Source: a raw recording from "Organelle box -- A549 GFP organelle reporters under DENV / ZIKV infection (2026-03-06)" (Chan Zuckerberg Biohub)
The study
Live A549 human lung adenocarcinoma cells, each well carrying one GFP-tagged organelle marker (MAP4, TOMM70, VPS35, ATG101, ATP1B3 or PEX3), were imaged in 3D on a spinning-disk confocal every 6 h, in two uninfected replicate wells, a Dengue-infected well and a Zika-infected well. Filming began a few hours after virus was added to the infected wells; the dose is not given.

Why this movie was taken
It is one of 17 uninfected fields (wells A6 and B6) with the PEX3 marker, for comparison with 9 Dengue and 8 Zika fields. Nobody chose it for what it shows. Left panel: GFP-tagged PEX3, marking peroxisomes, as the archive's maximum projection, which may not span the cells' whole depth; gamma 0.7, fixed contrast, the brightest parts can saturate. Right panel: label-free phase of the same field, one plane, reconstructed from brightfield. Only 4 frames, at 0, 6, 12 and 18 h after the first; 0.353 µm per pixel. Cells can move, divide or detach unseen between frames. Bleaching, drift and focus are not corrected. Fields of one well may overlap and are not independent replicates.

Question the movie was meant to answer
Without virus, how are PEX3-marked peroxisomes distributed, and what, if anything, changes in them or in the cells' number, shape and arrangement over 18 h?

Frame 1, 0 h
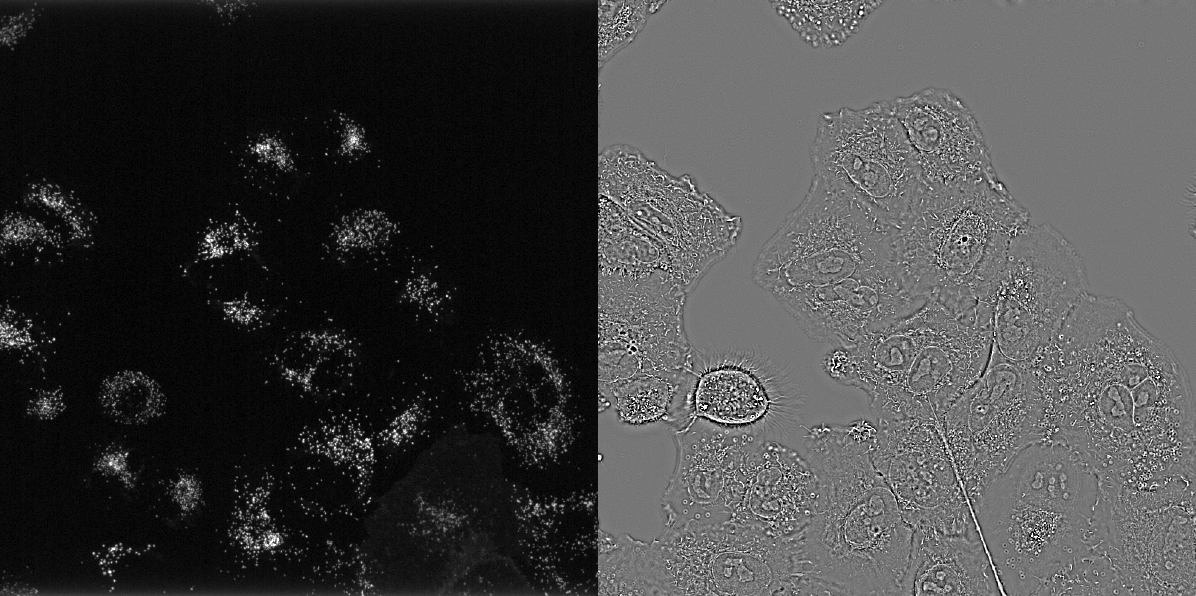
These A549 cells are lung epithelial tumour cells growing as a flat, cohesive sheet, and GFP-PEX3 marks their peroxisomes. PEX3 sits in the peroxisomal membrane and docks PEX19, which delivers newly made membrane proteins. Peroxisomes shorten very-long-chain fatty acids, help make ether lipids, handle hydrogen peroxide and carry some of the antiviral adaptor MAVS. In other work, flavivirus capsid proteins bind PEX19 and peroxisomes are lost, although a Zika capsid that cannot bind PEX19 still depletes them in A549 cells (PMC8874546). This uninfected field shows what growth and time in culture do alone.

At the start the cells look healthy and the sheet is not confluent: about a third of the field is bare, and spread cells hold broad, thin lamellae against it. Each cell carries many separate peroxisomal puncta. In several cells they crowd beside the nucleus, probably near the centrosome, where microtubules converge; in others they scatter more widely. A large cell with a lobed or multiple nucleus has them all around it, and a smaller cell in the middle of the sheet has them around two adjacent nuclei.

One cell has rounded up, still tethered by retraction fibres, and its peroxisomes form a ring around a depleted centre. That fits mitosis, with the spindle and chromosomes taking up the middle. Chromosomes are not labelled, though, and the two spindle-pole clusters described in dividing HeLa and HEK293 cells (PMC2633614) are not seen, so the stage is open. One broad cell near the lower edge, and part of a cell touching it, also have a faint diffuse signal, perhaps PEX3 outside peroxisomes or autofluorescence.

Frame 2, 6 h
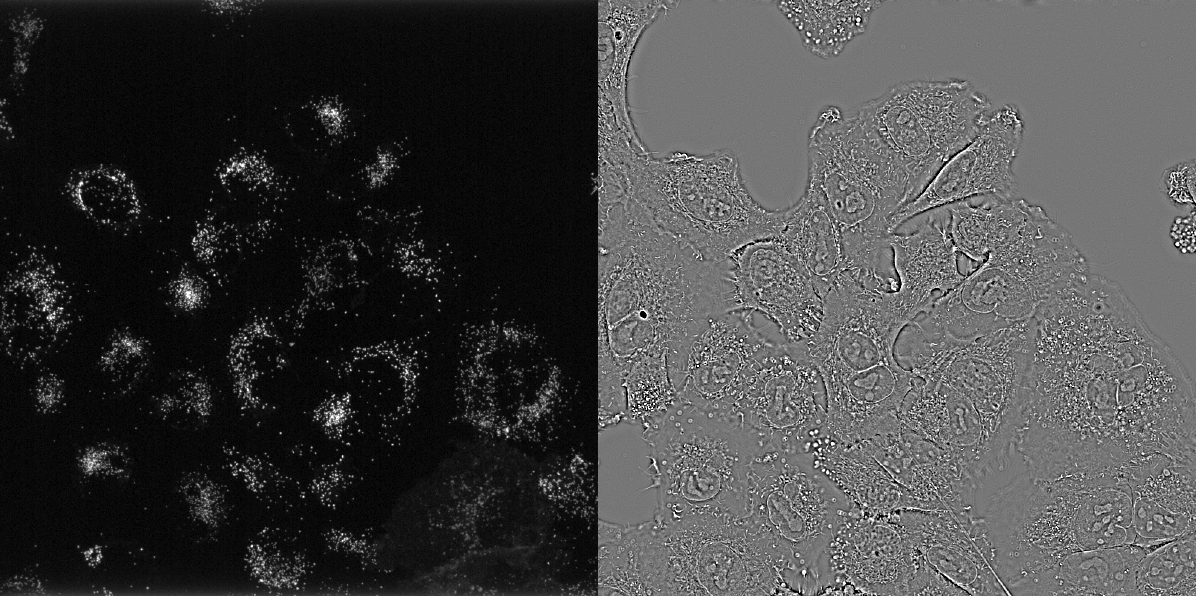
The sheet is closing up and rearranging. Cells at its left side have spread and moved into the open lane, so the two groups now touch across most of what was bare substrate, and bare area falls from about a third to a quarter of the field. Elsewhere narrow gaps and steep edges have opened between neighbours, and one cell at the upper margin has become narrow and elongated, so cells are also pulling on or sliding past one another.

The rounded cell is gone, and two similar flat cells lie side by side near its place, each with its own peroxisome group. They are probably its daughters, which would support the mitosis reading, though the division went unseen and neighbours also moved in. Together they show more resolved puncta than the rounded cell did, roughly 130 against 80. This neither proves nor rules out the link, because the tall cell may not have been captured in full.

Two cells, one in the middle and one at the left of the sheet, have paired nuclei with peroxisomes massed along one side, so they are probably binucleate; the middle one is likely the paired cell of the first frame.

Peroxisomes remain plentiful and separate, with no obvious overall loss of PEX3 signal. Their arrangement differs between cells: a newly spread cell has them lining its nucleus, while a compact neighbour has one dense cluster, probably reflecting cell shape and microtubule layout. The large cell with a lobed or multiple nucleus still has them all around it, and the faint diffuse signal in the broad cell persists.

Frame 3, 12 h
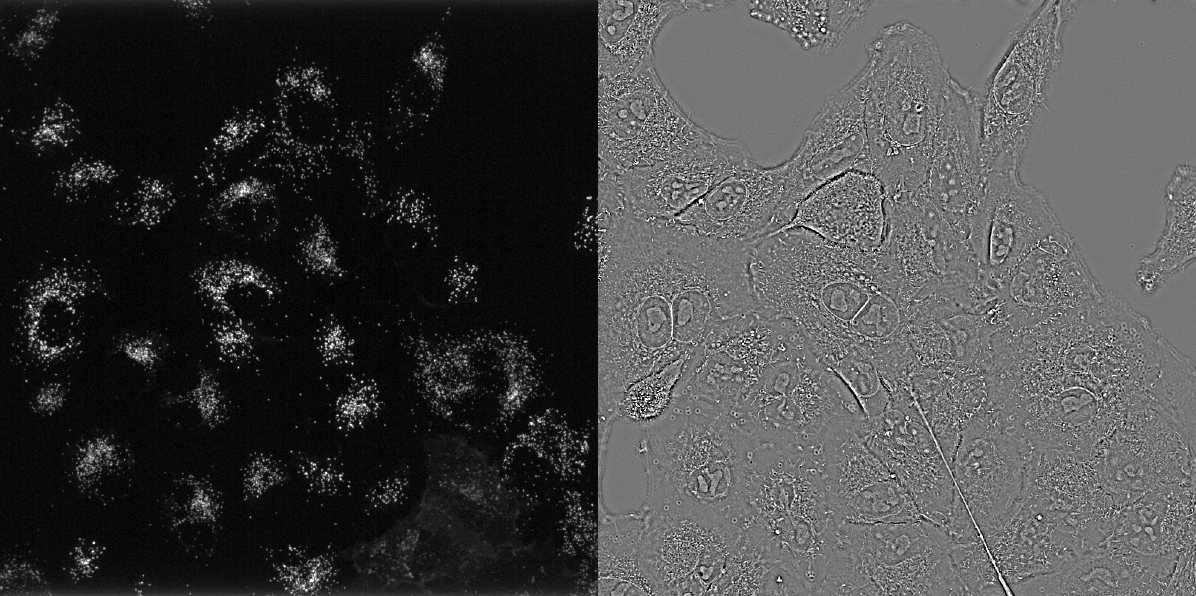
The sheet is still growing and closing up. Cells have sealed most of the internal gaps seen at 6 h, while its upper edge pushes outward and an elongated cell reaches into open substrate. On the left, the cell whose peroxisomes lined its nucleus has been replaced by two similar neighbours meeting at a straight border, each with its own peroxisome group. They are probably daughters of an unseen division, though migration could also have paired them.

The two probably binucleate cells in the middle and left of the sheet keep their paired nuclei, each pair sharing one crescent or ring of peroxisomes. The left cell was paired in almost the same place at 6 h and the middle one has probably moved toward the upper margin, so the state was not made in this interval. Failed cytokinesis or fusion could have produced it earlier, but two tightly packed cells remain possible. A polygonal cell near the upper margin has steep borders and peroxisomes capping one side of its centre, so it is probably contracted or squeezed by neighbours.

Peroxisomes remain abundant separate puncta, without obvious clumping or general PEX3 loss. Their layout changes with cell rearrangement. The faint diffuse signal persists at the lower edge, and the area it fills now holds two separate groups of dim puncta, so at least two touching cells probably share it.

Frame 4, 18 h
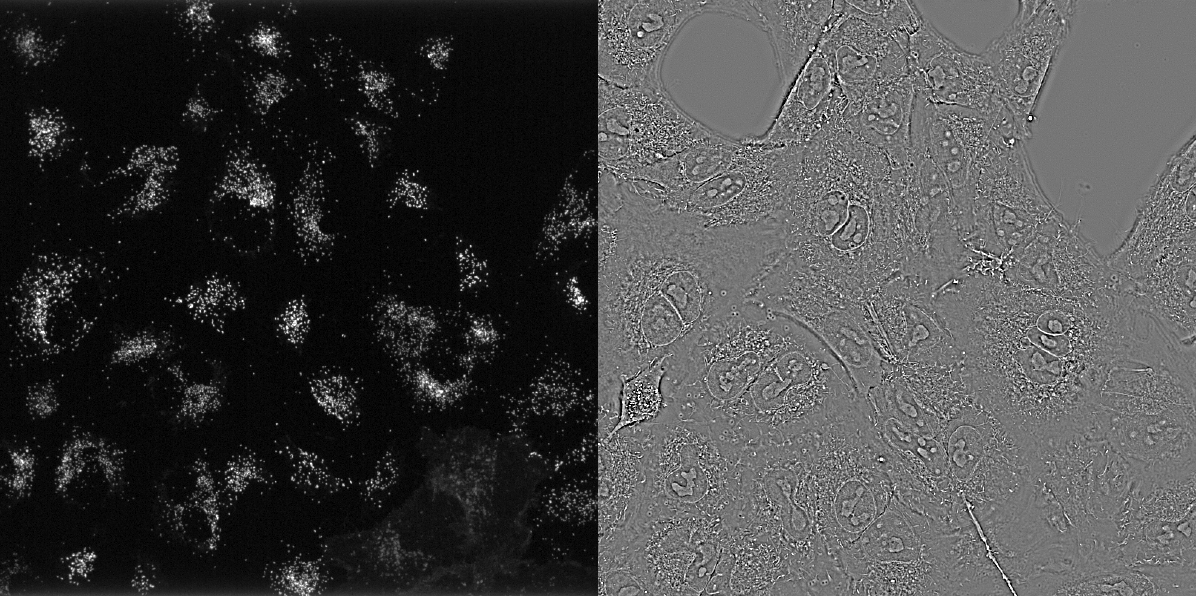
The cells now cover about nine-tenths of the field. Those along the upper edge have advanced and joined the left-hand group, reducing the open bay there to a rounded gap of about 1,000 µm², while the cells at the right margin have spread inward to meet the sheet, leaving a wedge of bare substrate above. More peroxisome groups fill the upper region, consistent with cells moving in, dividing unseen, or both.

The steep polygonal cell is gone. A broad, flat cell with two apposed nuclei occupies its place, with peroxisomes capping one side, densest beside the nuclei and probably near the centrosome. It is more likely the neighbouring binucleate cell, which has left its earlier position, since its paired nuclei and total peroxisome signal match that cell. The polygonal cell could instead have re-spread, because its cap looked similar and its steep body may have hidden both nuclei and signal. The left binucleate cell keeps its paired nuclei, which favours a lasting state. Below it, the small compact cell remains small and is now spiky, perhaps retracting under crowding, yet it keeps about as many puncta as before.

The large cell has shifted roughly 30 µm toward the centre of the sheet since the start, and about three nuclear profiles now show in it. Its peroxisomes have regrouped from a ring into arcs, yet remain abundant separate puncta. Eighteen hours without virus thus brought rearrangement, with no evident general loss of PEX3: resolved puncta rose by about half while covered area rose by about a third.

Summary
A549 cells spread, crawl and probably divide until they form a nearly continuous sheet, and their peroxisomes are redistributed as the cells change shape. GFP-PEX3 sits in peroxisomal membranes, where it helps bring in new membrane proteins.

At 0 h the sheet had wide open lanes, and one rounded, probably mitotic cell held its peroxisomes in a ring. By 6 h cells had bridged the left-hand lane while gaps opened elsewhere, and two flat cells, probably daughters, lay near the rounded cell's site. By 12 h most internal gaps had closed and the upper edge was advancing. By 18 h cells covered about 90% of the field, up from 68%, leaving one rounded hole and some open substrate along the top and upper right. More peroxisome groups were in the field, through migration, unseen division or both.

Peroxisomes stayed as abundant separate puncta throughout. They formed one-sided clusters, scattered groups or perinuclear rings, probably reflecting microtubule layout and cell shape.

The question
Without virus, peroxisomes are numerous, discrete and mostly gathered around or beside the nucleus, with marked differences between cells. All four frames show this clearly. Resolved puncta rose from about 2,000 to 3,000, slightly faster than covered area, and their typical brightness held steady, so no general loss is evident from 0 to 18 h. One other field of this well and one of the second uninfected well also gained puncta as they filled. No obvious clumping appeared, and isolated puncta kept the same average shape, though rods much shorter than 1 µm would look round. Cells visibly became more numerous and crowded, closing most open space, as comparison of 0 with 18 h shows best.

The movie answers the question only partly. Six-hour gaps prevent reliable tracking, so division and migration cannot be separated. The projection, crowding of puncta, uncorrected bleaching and possible saturation make small changes in peroxisome number or brightness uncertain, and no count per cell was possible. This is one field, and it cannot by itself show any effect of virus.

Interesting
1. A patch at the lower edge carries diffuse, outline-filling signal and dim puncta in every frame. It starts as one broad cell and part of a neighbour and holds two puncta groups from 12 h, so at least two touching cells probably share it; they may be sisters that inherited the trait. Some PEX3 may lie outside peroxisomes, or the cells may be autofluorescent; I am confident of the signal, not its cause. An untagged control and co-staining for PEX14, catalase, ER and mitochondria would test this.

2. Several cells appear bi- or multinucleate, two probably by 6 h and one of these already at 0 h. The large multinucleate-looking one shows close to 300 resolved puncta at 0, 6 and 12 h, when most separate groups hold about 30 to 70. Peroxisome number may scale with cell size or ploidy. Multinucleation is likely, scaling a guess. DNA and membrane labels with 3D peroxisome counts per cell would test it, and frequent imaging would separate failed cytokinesis from fusion.

3. A small cell at the left looks compact in all four frames and is spiky by 18 h, yet keeps a peroxisome cluster of similar count. It may be losing a competition for space before extrusion, or dying slowly; persistence is fairly sure, fate unknown. Longer, faster imaging with a caspase reporter and death dye would distinguish these.

